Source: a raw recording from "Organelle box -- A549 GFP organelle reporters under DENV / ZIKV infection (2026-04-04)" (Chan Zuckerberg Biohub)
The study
Live A549 human lung adenocarcinoma cells, each well carrying one GFP-tagged organelle marker, were imaged in 3D on a spinning-disk confocal under three conditions, one well each: uninfected, Dengue-virus-infected and Zika-virus-infected.

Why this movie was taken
It is one of nine uninfected control fields (well A1) for the LAMP1 marker, kept for comparison with eight Dengue (A2) and eight Zika (A3) fields; fields of one well may overlap and are not independent replicates. Two grey panels show the same field. Left: GFP-LAMP1 (lysosome marker), maximum projection that may not span the cells' whole depth, gamma 0.7, fixed contrast; the brightest parts can saturate. Right: label-free phase, one plane, reconstructed from brightfield. There are only 5 frames, at 0, 6, 12, 18 and 24 h after the first; cells can move, divide or detach unseen between them. Scale 0.352 µm per pixel. No virus was added to this well, and no nuclear or infection channel is shown. Bleaching, drift and focus are uncorrected. Nobody chose the field for what it shows, so it may be uneventful.

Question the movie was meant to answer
Without virus, how do the LAMP1 signal and the cells' number, shape and arrangement compare across 24 h, if they change at all?

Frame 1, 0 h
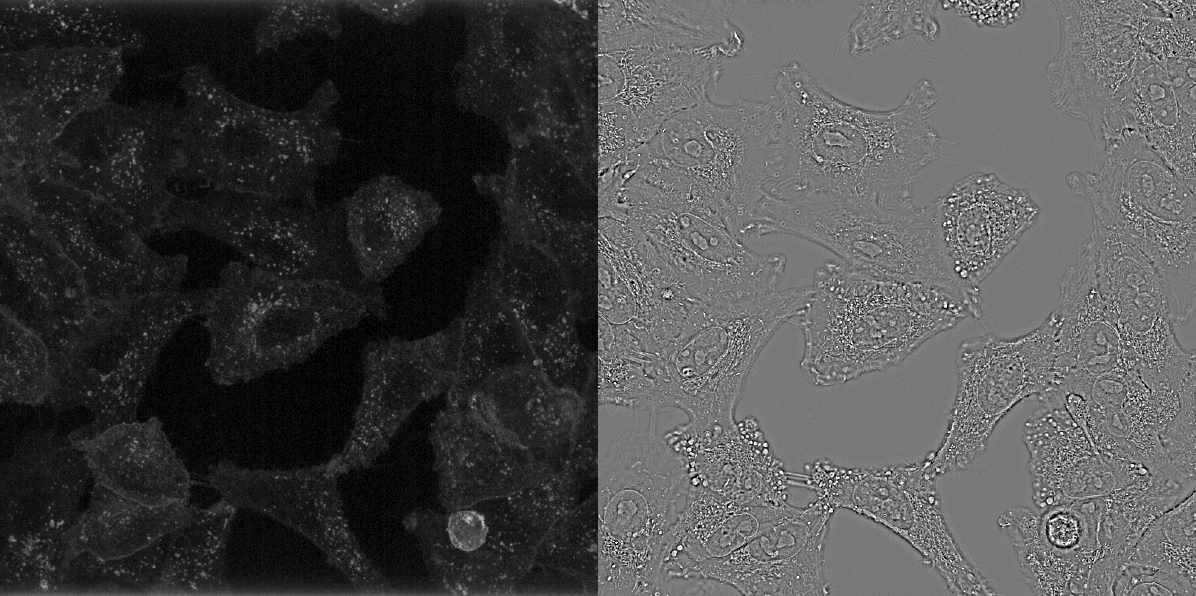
These A549 cells are running their ordinary degradative system, with no virus added. LAMP1 is a heavily glycosylated protein that spans the membrane of lysosomes and late endosomes, where its sugar coat helps shield that membrane from the acid hydrolases inside. It is made in the ER, passes through the Golgi and reaches lysosomes directly or by way of the plasma membrane [PMC13193097]. Motors then carry lysosomes along microtubules, inward with dynein and outward with kinesins, so their position shifts with nutrients and signalling. This field provides the baseline against which Dengue and Zika effects can be judged.

At the start, most cells are well spread and attached, with clear nuclei and nucleoli in phase, but the sheet is incomplete: about a fifth of the field is bare, giving cells space to migrate or divide into. LAMP1 marks many separate puncta scattered through the cytoplasm; in the central cell they gather around the unlabelled nucleus. A fainter haze and cell outlines probably reflect LAMP1 in the plasma membrane and other compartments. Thin strands join two cells across a gap, perhaps retraction fibres. One small round cell, about 14 µm across, has a bright rim; rounding concentrates membrane in projection, and this cell could be dying, loosely attached or mitotic.

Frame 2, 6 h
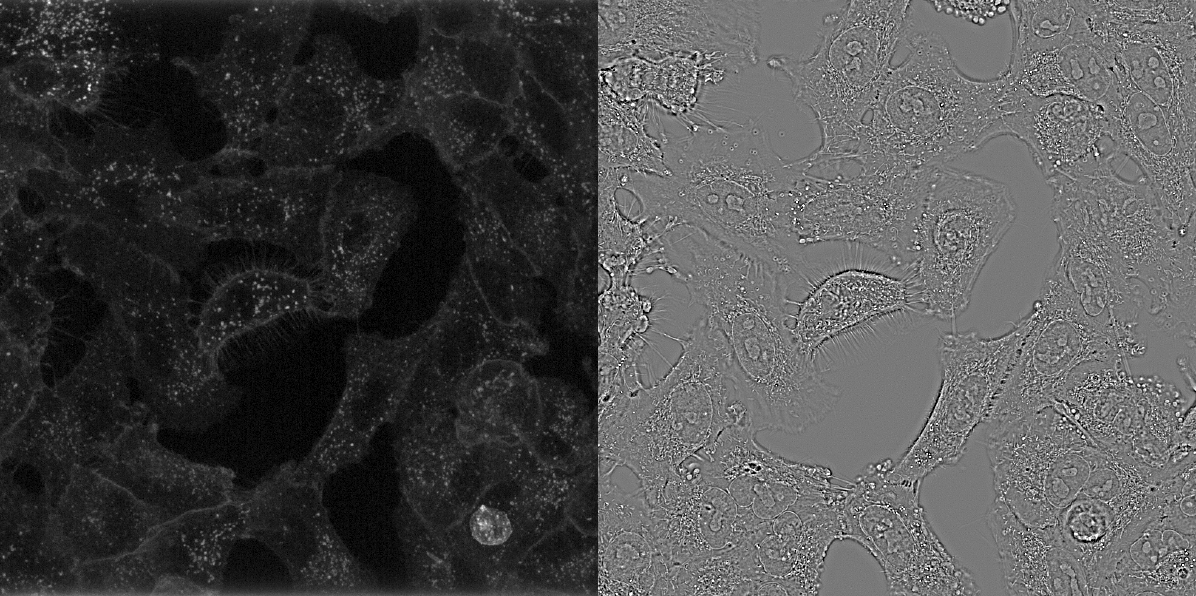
The cells are rearranging their adhesions and closing about half of the bare area. Several now occupy the upper opening, and a neighbour has pushed a thin, flat sheet into the central space, probably a lamellipodium driven by actin polymerisation. Migration and spreading could account for this; six-hour sampling cannot exclude division. The compact cell beside the central cell appears to have flattened, its LAMP1 puncta now dispersed beside and below the nucleus.

The probable central cell has done the reverse. It has contracted into a narrow body fringed by fine retraction fibres, membrane tethers left where the edge withdrew from still-attached sites. LAMP1 faintly marks these fibres, supporting a plasma-membrane pool. Its puncta look brighter and coarser, but thickening of the cell could pack lysosomes into projection without more LAMP1. Contraction could reflect migration, early mitotic rounding or stress; retraction fibres form in mitotic and interphase rounding alike [PMC10165398].

At the upper left, another contracted, fringed cell and the flatter region beside it now carry coarse, bright LAMP1 puncta, clearly stronger than in the rest of the field. Because the flatter region has them too, thickness alone is a poor explanation; these cells may express more LAMP1, hold larger lysosomes, or have moved into view.

A bright round cell remains near its earlier position. If it is the same one, six hours of rounding makes ordinary mitosis less likely.

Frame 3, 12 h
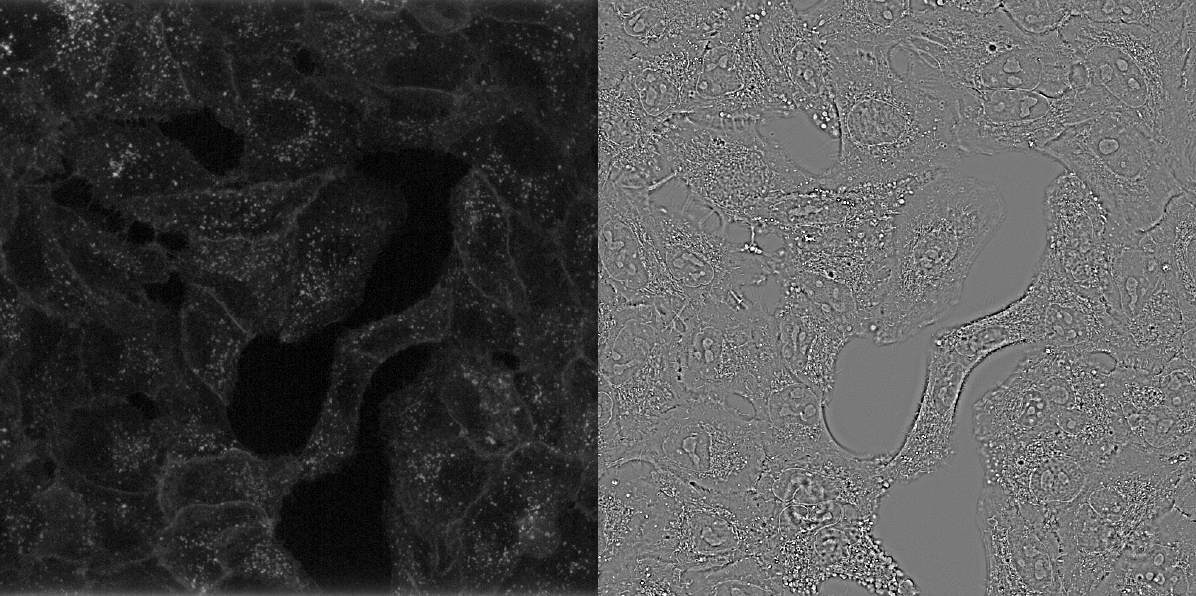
The sheet is still closing, but unevenly: total bare area falls by about a third while one part reopens. Cells have spread into the upper-left gap and the left side of the central one. On the opposite side, the cells bridging the opening have lost contact with their right-hand neighbours, leaving a new cleft. At 6 h the upper part of the bridge was one cell with one nucleus; two narrow cells, each with a smaller nucleus, now lie end to end there with a LAMP1-marked border between them. They are probably daughters of an unseen division, although a neighbour could have moved in. Their smooth, concave free edges suggest actomyosin tension between anchored ends. The cell above has flattened into a broad lamella facing the gap.

The contracted, fringed cell is no longer recognisable; spread cells without fibres occupy its area. It may have respread, moved or divided. None of these cells has its coarse, bright puncta, which fits thickness having exaggerated them. The bright round cell has also gone, so it may have detached or flattened. A round body elsewhere in phase lacks comparable LAMP1 brightness, so it is not clearly the same cell.

Coarse, bright puncta persist at the upper left. Elsewhere LAMP1 stays punctate, with no obvious field-wide shift in lysosome distribution.

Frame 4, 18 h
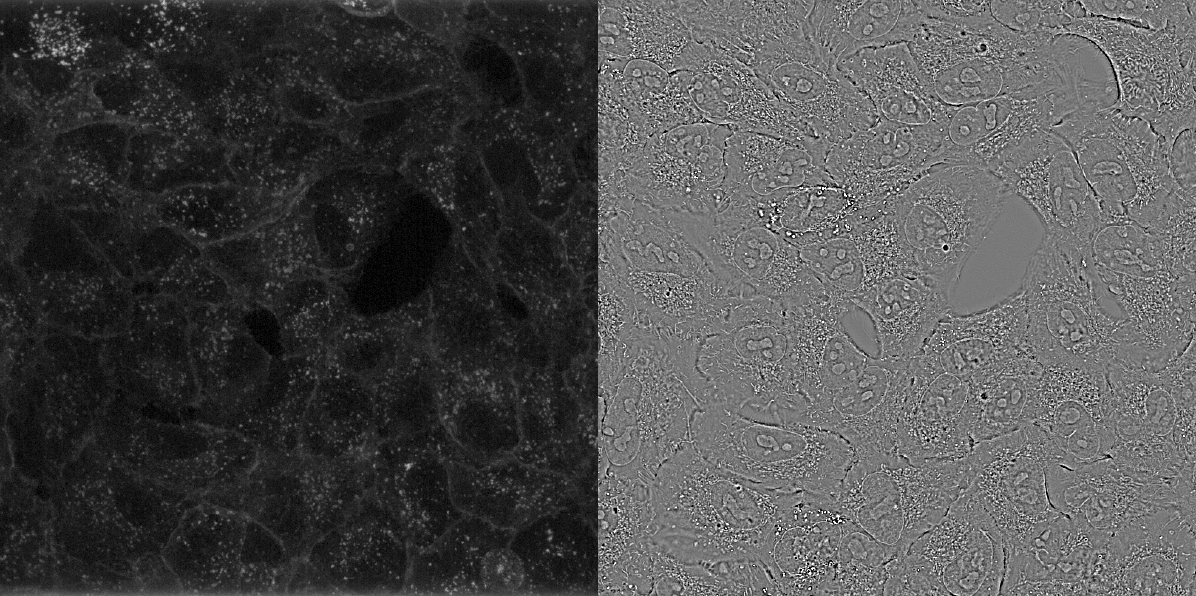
The monolayer has now closed most of its remaining open space, including the cleft that opened by 12 h; bare area has dropped from just under a tenth of the field to 1–2%. Spread, nucleated cells fill the lower gap and the cleft beside the bridge. The two narrow bridging cells are no longer recognisable, and the bridge has probably broadened as its neighbours crawled in. Division may have added cells, but no clear mitotic figure is visible. One oval opening 40–50 µm long remains, with what is probably the same lamella-bearing cell still on its left edge, and a narrow slit about 18 µm long persists to its left. A small bare area has appeared at the upper right, so contacts are still being remodelled.

Crowded cells are now more polygonal, with LAMP1 outlining many shared borders, probably as overlapping or upright plasma membrane. Lysosomes remain punctate. The lamella-bearing cell has a LAMP1 ring about 2.5 µm across around a body that is dark in phase, opposite to the light, dense nucleoli; this suggests an enlarged lysosome or other vacuole with dilute contents, although focus can also change phase contrast. Coarse, bright puncta remain at the upper left, now in two clusters, probably in separate cells; this is a lasting local difference, not a field-wide increase.

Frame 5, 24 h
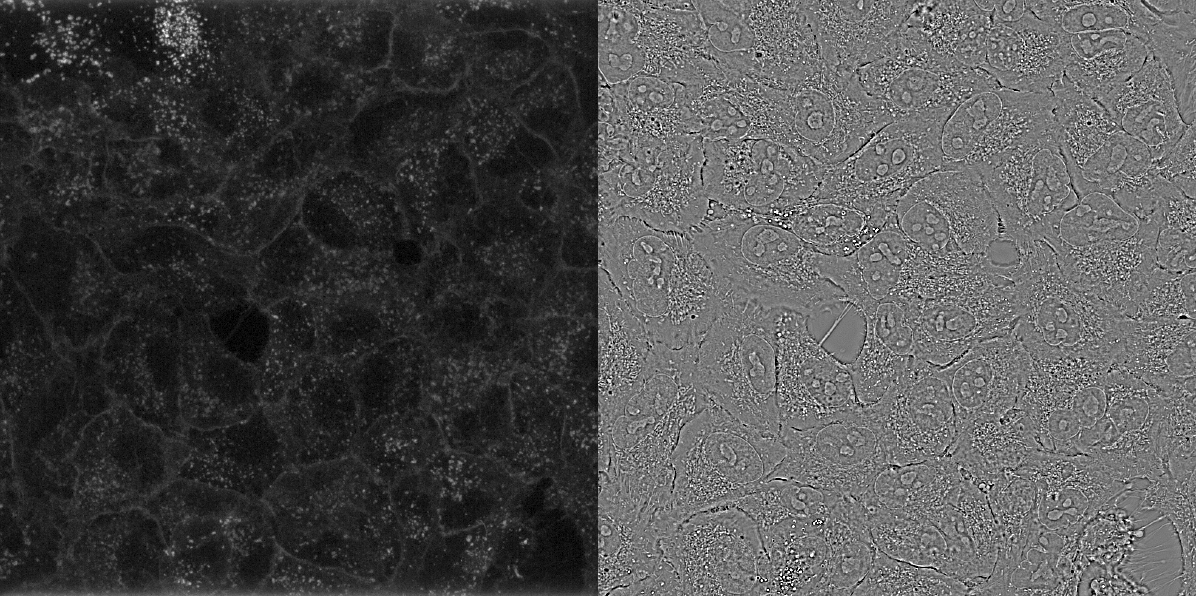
The monolayer has almost sealed its largest gap, but tension is probably still opening others. Cell bodies, lysosomes included, now fill most of the oval opening, leaving a pore about 8 µm wide. Neighbours probably crawled in; actomyosin contraction around the rim could help. The probable lamella-bearing cell is more compact, its lysosomes spread beside the nucleus, and its LAMP1 ring is no longer visible.

The upper-right bare area has filled, whereas the slit left of the old opening has widened to about 18 µm, doubling its area. A straight LAMP1-marked tether spans it, suggesting that cells separated while still joined by membrane. At the lower right, a granular cell has contracted beside a new space with retraction fibres, from migration or stress, or possibly early mitotic rounding.

The two upper-left clusters of coarse, bright puncta persist, and the second is now the brighter; its cell may have moved further into view or become thicker. Elsewhere LAMP1 remains punctate, so over 24 h this control shows crowding and remodelling without an obvious field-wide lysosomal shift. Visible nuclei have roughly doubled since the start, which fits proliferation, but no division was captured.

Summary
These uninfected A549 cells maintain a dispersed lysosomal system while turning a patchy culture into a nearly continuous sheet. LAMP1 marks lysosomes and late endosomes, which motors are known to distribute along microtubules. A fainter LAMP1 pool at cell edges is probably plasma membrane.

At 0 h, spread cells bordered wide spaces, about a fifth of the field. By 6 h, half of that was covered: cells occupied the upper opening and one extended a probable lamellipodium, while others had contracted, leaving retraction fibres. At 12 h, total bare area was still falling, but a new cleft opened beside two narrow bridging cells, suggesting that crawling and contractile tension act together. These two cells lie where one cell lay at 6 h and are probably its daughters. By 18 h, only 1–2% of the field was bare. By 24 h, cells had almost sealed the largest opening, though a smaller gap had widened and another cell had contracted at the lower right. LAMP1 stayed punctate throughout. Migration, spreading and probably proliferation closed the sheet, although no division was captured.

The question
The movie answers this partly. Between 0 and 24 h, the nuclei visible in phase rise, by eye, from about twenty-five to about fifty. One doubling in 24 h fits the mean time of about 21 h between A549 mitoses measured elsewhere [PMC4964947], but cells entering the field cannot be excluded. Cells change from broadly spread or elongated beside open space (0–12 h) to crowded and more polygonal (18–24 h); two other control fields of this well also close from about a third bare to nearly none. LAMP1 remains mostly punctate, with no obvious field-wide redistribution. Puncta density per covered area changes little (about 19 to 22 per 1000 µm²), mean signal there rises by about a fifth, and more borders carry signal; the strongest coarse, bright puncta form a lasting group in a few upper-left cells from 6 h on. Total LAMP1 per cell remains unresolved because cell thickness, projection depth, bleaching and focus affect brightness. One field cannot represent the well, and crowding must be considered when comparing infected fields.

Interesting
1. Upper-left cells carry coarse, bright LAMP1 puncta in every frame from 6 h, in two clusters at 18 and 24 h. They could be related high expressers or have enlarged or more numerous lysosomes. The difference is clear, its cause uncertain. Frequent imaging with a nuclear marker would test lineage; endogenous LAMP1 staining and a cathepsin activity probe would test expression and lysosomal state.

2. LAMP1 faintly marks retraction fibres (6 h), a gap-spanning tether and many borders (24 h). This probably reports surface LAMP1, although overlapping membrane adds brightness; newly made LAMP1 does pass through the plasma membrane in HeLa cells [PMC13193097]. I am moderately confident. Staining unpermeabilised cells with an antibody to LAMP1's luminal domain would test it.

3. One cell shows a LAMP1 ring about 2.5 µm across at 18 h, no longer visible at 24 h. It surrounds a body that is dark in phase, opposite to the nucleoli, so an enlarged lysosome or vacuole with dilute contents is plausible, but focus also affects this contrast and it could have moved out of the plane. Confidence is low. Imaging full volumes every few minutes with dextran, LC3 and acidity probes would distinguish these.

